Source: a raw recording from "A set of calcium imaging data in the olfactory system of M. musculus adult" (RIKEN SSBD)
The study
In vivo two-photon GCaMP imaging at several stages of the adult mouse olfactory system (sensory neuron cell bodies, their axon terminals in glomeruli, mitral/tufted cells), comparing activity during nasal airflow and during odors at several dilutions.

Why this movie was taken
One of many recordings in the collection, not chosen for its content. A tracheotomized mouse expressing GCaMP3 (brighter when calcium rises) is exposed for 12 s to octylamine 1:100 (odor and dilution inferred from the file label). The structures are inferred to be mitral/tufted dendrites in glomeruli. Artificial sniffing, one cycle per 0.6 s (inferred). Stimulus times are not recorded; onset is put at about 55 s by inference. Both panels show the same 274 x 24 µm strip, 0.66 µm per pixel. Top: fluorescence, gray, fixed contrast, lightly smoothed. Bottom: dF/F against the mean of 48-53 s, 4 µm blur: black no change, red +30%, yellow +80%, white +150% or more, blue -25%, cyan -50%. 294 frames, 0.095 s apart, each the mean of 3 scans, covering 48.0-75.9 s of an 81 s recording. Detector offset not subtracted; no motion or bleaching correction.

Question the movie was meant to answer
Does calcium in this strip change around the odor exposure, and if so when, where and in which direction?

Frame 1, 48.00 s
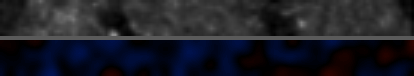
The strip probably crosses the glomerular layer of the olfactory bulb, where sensory axons expressing the same odorant receptor converge and excite the apical dendrite tufts of mitral and tufted cells. Three stretches of GCaMP3-bearing neuropil, each tens of micrometres wide, are separated by two dark gaps. They are plausibly neighbouring glomeruli, with the gaps being vessels or unlabelled juxtaglomerular cells, and the compact bright spots beside the gaps may be thick dendrites or small somata.

In such dendrites, glutamate from the axons drives depolarization and calcium entry, which brightens GCaMP3, while periglomerular and short-axon cells supply inhibition that can lower ongoing calcium. Because the trachea is opened, artificial sniffing sets nasal airflow, and airflow alone can drive some glomeruli in other studies. Octylamine, an amine, will test which glomeruli are excited, suppressed or indifferent on top of that rhythm.

At present, about 7 s before the inferred onset, the dendrites are at rest or in ordinary ongoing activity. Resting fluorescence outlines the neuropil, and dF/F shows only weak, scattered departures, slightly below the mean across much of the left and middle stretches and mixed on the right. No glomerulus-wide response stands out; photon noise or sniff phase could explain this patchwork, and one frame cannot separate them.

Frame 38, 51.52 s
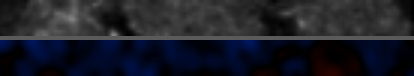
The dendrites of the left and middle glomeruli already pulse faintly at the pace of the artificial sniff, while those of the right one stay quiet. GCaMP3 on the left swells and sinks by about 4-5% around its mean roughly every 0.6 s, with crests near 48.3, 48.9, 49.4, 50.1, 50.6 and 51.2 s. The middle neuropil does the same more weakly and less regularly, by about 2%, close to the left one's phase. The right neuropil shows no such rhythm above its noise. No glomerulus develops a sustained rise or fall.

So part of the shifting patchwork is sniff phase rather than photon noise. Each inhalation probably delivers a small packet of glutamate from receptor axons; in other studies about half of glomeruli receive airflow-driven axon input, in glomerulus-specific amounts (PMC13116878). Faint ambient odor could do the same. The processes do not shift measurably sideways, and a focus shift would be expected to touch all three stretches.

Against this background, an odor response has to be larger than these ripples and outlast several sniffs.

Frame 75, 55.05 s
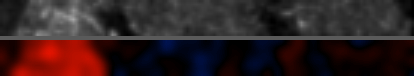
The dendrites of the left glomerulus abruptly take up calcium together, far beyond their resting ripple. From about 52 to 54 s they still pulse once per sniff around a level 2-3% below their mean, and the last small crest, near 54.85 s, reaches only about +7%. By 55.05 s GCaMP3 is up roughly 20-30% across the whole stretch, as far as the dark gap. The fine processes brighten in place, including the oblique one running toward the gap, so calcium rather than tissue movement explains the change.

This shared rise with a sharp edge supports the stretch being one glomerulus, whose tufts share input from one receptor type. Probably octylamine has reached those sensory neurons, and axonal glutamate, reinforced by coupling among the tufts, depolarizes the dendrites. A single exceptionally strong airflow pulse or spontaneous burst remains possible until the rise outlasts several sniffs.

The middle neuropil keeps its small, uneven pulses, the largest about +9% near 53.05 s. The right one drifts up by only 2-3% after 54.4 s, too little to call a response.

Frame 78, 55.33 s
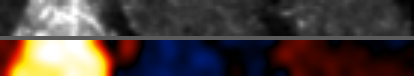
The tufts of the left glomerulus are being driven hard: within 0.3 s, about half an artificial sniff, their GCaMP3 signal climbs from roughly +25% to about +140-150% in the brightest core. The steepest gain comes by 55.14 s, when most of the tuft is already near +70-80%, and the increments then shrink. All the processes brighten together and the borders stay put, so calcium rises throughout the glomerulus rather than spreading as a wave. This is some twenty times the resting sniff ripple and fits a synchronous volley of receptor axon input, probably octylamine carried by one inhalation, amplified by dendritic coupling and voltage-gated calcium entry. The slowing may reflect falling input, recruited inhibition or the indicator's own kinetics.

The middle neuropil becomes more evenly dim from 55.24 s, by only about 3-4%. Lateral inhibition could do this, but single moments as dim occurred at rest, so it must persist to count. The right stretch's weak rise at 55.33 s, about +6%, is equally provisional.

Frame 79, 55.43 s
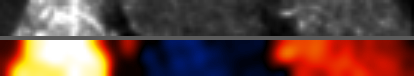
The dendrites of the right glomerulus now fire up too. Within about 0.1 s GCaMP3 there goes from a weak rise of roughly 6% to about 25-45%, across the whole stretch and ending sharply at the dark gap. The process beside that gap brightens most clearly in place, so this is calcium entry, and the faint rise at 55.33 s was probably its foot.

The right glomerulus starts about 0.35 s after the left one, more than half an artificial sniff, while the neuropil between them does not rise, so excitation is not simply spreading across the tissue. The lag is close to fixed: in three sister recordings with the same odor it is 0.31-0.35 s. More likely each glomerulus has its own receptor input and its own latency within the sniff. In other studies mitral/tufted responses to one inhalation vary widely in latency, a diversity that starts in the sensory input and may be widened by feedforward inhibition (PMC6597857).

The left tufts reach the crest of this first odor pulse, one sniff period after their last small resting crest, so the drive appears locked to inhalation. The middle neuropil stays about 4% down where a resting sniff pulse would be expected, suggestive of lateral inhibition but still very small.

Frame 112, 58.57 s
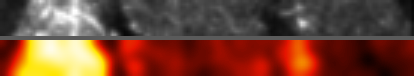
The two excited glomeruli now part ways. The left tufts hold a plateau built from one calcium pulse per sniff: GCaMP3 crests near +135-145% every 0.6 s and sinks to about +115% at first and +97% later, while its sniff average eases from about +133% to +119%. Octylamine-driven, inhalation-paced input, rather than a spontaneous burst, is now the better reading. The right tufts are transient: they peak at about +130% at 55.8 s, halve by about 56.8 s and lie within about 10-20% of rest across most of the glomerulus by 58.57 s. The left response shows that odor is presumably still flowing, so feedback inhibition or waning axonal release probably cuts them off.

Beside the gap, one compact structure stays near +50% while surrounding neuropil fades, perhaps a juxtaglomerular cell or a dendrite of a longer-firing cell.

The middle glomerulus reverses. It stays 4-5% down for about one sniff, without its usual pulse and slightly below any sniff-averaged level at rest, then crosses baseline near 56.3 s and reaches a broad +15-20% from about 57.4 s. Brief lateral inhibition followed by delayed weak excitation or rebound would fit, but the dip is small and not equally deep in every sister recording.

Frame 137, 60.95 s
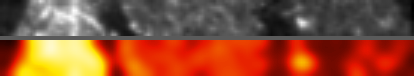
The middle glomerulus is being slowly recruited: its GCaMP3, averaged over each sniff, doubles from about +18% to +36% across nearly the whole stretch, strongest beside the left gap. A rise that keeps building over four sniffs makes rebound from brief inhibition less likely. Delayed, weak excitation that summates from sniff to sniff, or gradual loss of inhibition, fits better. Small sniff pulses of a few percent ride on the climb, cresting about 0.1 s after those on the left. The processes stay in place, so a focus shift is also less likely.

The left tufts keep pulsing on every sniff, with crests near 58.95, 59.52, 60.19 and 60.76 s at +123-135% and troughs near +85-100%. Receptor axons therefore seem to reactivate them with each inhalation, and the sniff average drifts down only from about +119% to +108%.

The right glomerulus stays near +13-19% until about 60.3 s, then its far part rises from below +10% to about +20-30% by 60.95 s, with one small bright process brightening in place. The compact structure by the gap also rises, to about +60%. This may be a second, partial burst in some dendrites as inhibition relaxes, still provisional.

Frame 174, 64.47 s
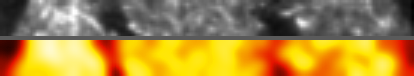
The middle and right glomeruli are now strongly recruited alongside the left one, and all three pulse with every sniff. The middle tufts' sniff-averaged GCaMP3 doubles from about +36% to +73% by 63.1 s, then levels off near +70%, so build-up over roughly four sniffs gives way to a plateau. The right glomerulus's second rise, provisional before, is now real: it climbs without a pause from about +25% to nearly +70%, starting in patches around individual processes in its far part and then filling in. A fine process beside the gap also brightens in place by 64.47 s.

Sharp swings ride on these trends: about +57 to +86% in the middle, +52 to +80% on the right and +77 to +125% on the left over the last sniffs. The middle crests follow the left ones by about 0.1 s and the right ones by about 0.22 s, so each glomerulus has its own place in the sniff cycle.

The left average slips only from about +108% to +100%, so the late gain is not a uniform brightening. The gaps reach perhaps +30%, probably out-of-focus glow from active neuropil.

Octylamine accumulating at the receptors, summating glutamate or fading inhibition could drive the build-up. For the right glomerulus, early excitation, silencing and re-excitation fit inhibition that later weakens or is overcome, though this remains a guess.

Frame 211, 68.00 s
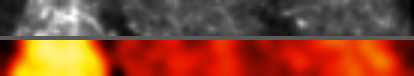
The dendrites of all three glomeruli lose their drive within one sniff, about 12.2 s after the left tufts first responded, which matches a 12 s octylamine exposure. Until then they pulse on steady plateaus, the sniff average being about +93% on the left, +76% in the middle and +79% on the right. The last full crests come at 66.75, 66.85 and 66.94 s. The next left pulse, on time at 67.42 s, reaches only +67%, the middle tufts fall to about +33% and the right ones to +48%, with the processes dimming in place.

In three sister recordings the same drop also comes 12.1-12.2 s after the first response, even though that response starts at slightly different times. So the odor probably did end here and a chance sniff failure is unlikely. The right tufts halve in 0.5 s, about twice as fast as in their earlier fade, which suggests that fade was drawn out by remaining input rather than by GCaMP3 alone. Fast removal of odor, or added inhibition, makes octylamine accumulating at the receptors less likely as the cause of the late build-up.

The left glomerulus then pulses again, to about +96% at 68.00 s, while the middle stays near +26% and the right, after a minimum of +33% at 67.90 s, is only starting to turn. Residual odor drawn in by another sniff could still excite a more sensitive left input.

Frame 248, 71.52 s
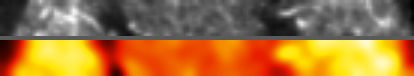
The right glomerulus is driven again: within 0.3 s its tufts jump from about +35% at 68.00 s to nearly +80% at 68.28 s, and the fine process beside the gap lights up in place. It then pulses with every sniff on a climbing level, the sniff average going from about +60% to +98% by 71.52 s, above its level late in the inferred odor period.

The left tufts resume pulsing without losing step, between about +60% and +95%, averaging near +75-80%. The middle glomerulus restarts weakly, averaging near +33%, and climbs to about +50%. Sniffing therefore continued through the drop, and what failed was mainly the odor drive carried by a sniff or two.

The pulses return with new timing. The middle crests now trail the left by about 0.25 s instead of 0.1 s, and the right by about 0.31 s instead of 0.22 s, as in all three sister recordings. Weaker residual odor could delay the slower glomeruli; in awake mice lower concentrations do delay mitral/tufted firing, though typically only by milliseconds (PMC4672005), so altered inhibition must also be considered.

Because the drop recurs 12 s after the first response, this is probably activity after the odor pulse: lingering octylamine, prolonged receptor firing or fading inhibition could sustain it. Rebound alone fits poorly with four seconds of build-up.

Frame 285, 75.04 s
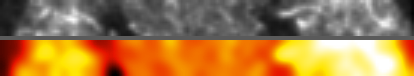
The left and right glomeruli now change places as the most active, but slowly. Averaged over each sniff, GCaMP3 in the left tufts slips from about +80% to +67% by 73.4 s and recovers slightly to +73%. The right tufts hold near +100%, sag to about +95% around 74 s and reach about +111% by 75.04 s, strongest in the far part. The middle ones stay near +55-60%. These trends are smaller than the swing within a single sniff: the right tufts cycle between about +80% and +125%, the middle between +42% and +72%, and the left between +59% and +88%. Left crests coincide roughly with the others' troughs, so a single view can exaggerate or hide the shift in balance.

Steady calcium some 8 s after the inferred odor end, renewed on every sniff, needs continuing drive, not just slow GCaMP3 decay. Octylamine lingering in the nose or prolonged receptor firing that each inhalation modulates could supply it. The gradual left decline probably reflects adaptation or clearing of its odorant; it could also relieve lateral inhibition of the right glomerulus, but this is only a guess, and the right gain is now small.

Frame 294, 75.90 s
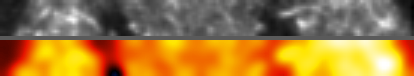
The dendrites end the movie still locked to the artificial sniff, with the glomeruli in different phases. The left tufts crest near 75.1 and 75.8 s, at about +75-80%, and sink to +67% at 75.42 s. Just then the middle tufts peak at about +73%, up from +42% at 75.13 s, and the right ones follow within 0.1 s at about +125%, between troughs near +90%. Both then fall back and are climbing again at 75.90 s.

The middle crests therefore trail the left by about 0.26 s and the right by about 0.33 s of a 0.6 s cycle, the same offsets held since pulsing resumed after the drop. Each inhalation probably delivers a pulse of axonal glutamate with a glomerulus-specific delay, and calcium clears partly between pulses; receptor kinetics, odor strength or feedforward inhibition could set the delay. A breathing-related focus shift is an unlikely source: the tissue shows no measurable sideways rhythm, and pulses of opposite phase in neighbouring glomeruli argue against shared movement.

All three glomeruli remain well above baseline as the movie ends, so their recovery is not seen.

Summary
In the olfactory bulb, receptor axons release glutamate onto mitral/tufted tufts within glomeruli, and local interneurons inhibit them; GCaMP3 reports the resulting dendritic calcium. The strip probably crosses three glomeruli. At rest the left and middle ones already pulse by a few percent every 0.6 s, the artificial sniff period; the right one does not. The left one responds first, to about +140% by 55.4 s, then holds a plateau of one pulse per sniff. The right one follows 0.35 s later, peaks near 55.8 s and is almost at rest by 58.6 s. The middle one dips by 4-5% for about one sniff, rises from 56.3 s and averages about +73% by 63.1 s, while the right one is re-excited. All three drop within one sniff near 67.2 s, about 12 s after the first response, then resume pulsing: the left slowly declines, the middle partly recovers, and the right builds to an average near +110%. Octylamine-driven, sniff-paced input shaped by inhibition is the likeliest explanation, but neither odor delivery, airflow nor inhibition was measured here.

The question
Yes for timing, place and direction. Calcium rises in all three glomeruli: left from about 55.0 s, right from 55.4 s with a second rise after about 60.3 s, and middle from about 56.3 s. The only candidate decrease is the middle glomerulus's 4-5% dip near 55.5 s. It falls just below resting sniff averages, but is clearly so in only two of the four recordings compared. Three sister recordings repeat the sequence, with the drop 12.1-12.2 s after onset each time, which ties it to a 12 s exposure more firmly than this trial alone. Still, stimulus times are inferred, and without an air-only trial the small resting pulses are the only measure of airflow-driven activity. Recovery is not seen.

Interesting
First, the right glomerulus fires, falls silent, then fires again while the left one stays active, in all four recordings. Early feedback inhibition that later weakens could do this; so could changing axonal release. The pattern is secure, the cause uncertain. Image axon terminals and tufts together, with GABA receptors blocked locally.

Second, activity outlasts the probable odor end by at least 8 s, and the right glomerulus grows beyond its late-odor level. Lingering odor, prolonged receptor firing or released inhibition could explain it. I am confident of the pattern, less so of its source. Record odor concentration in the nose with a photoionization detector, image longer, and switch to clean air or stop the sniffing after the odor.

Third, each glomerulus has its own sniff phase, and that phase shifts. The middle crests trail the left by about 0 s at rest, 0.1 s during the odor and 0.25 s after it; the right crests trail by 0.22 s, then 0.31 s. All four recordings agree. Falling odor strength or changing inhibition could retime the pulses. Confidence in the timing is high, in the cause low. Analyze it against recorded airflow, vary concentration and sniff rate, and use a calcium-insensitive label to exclude focus shifts.

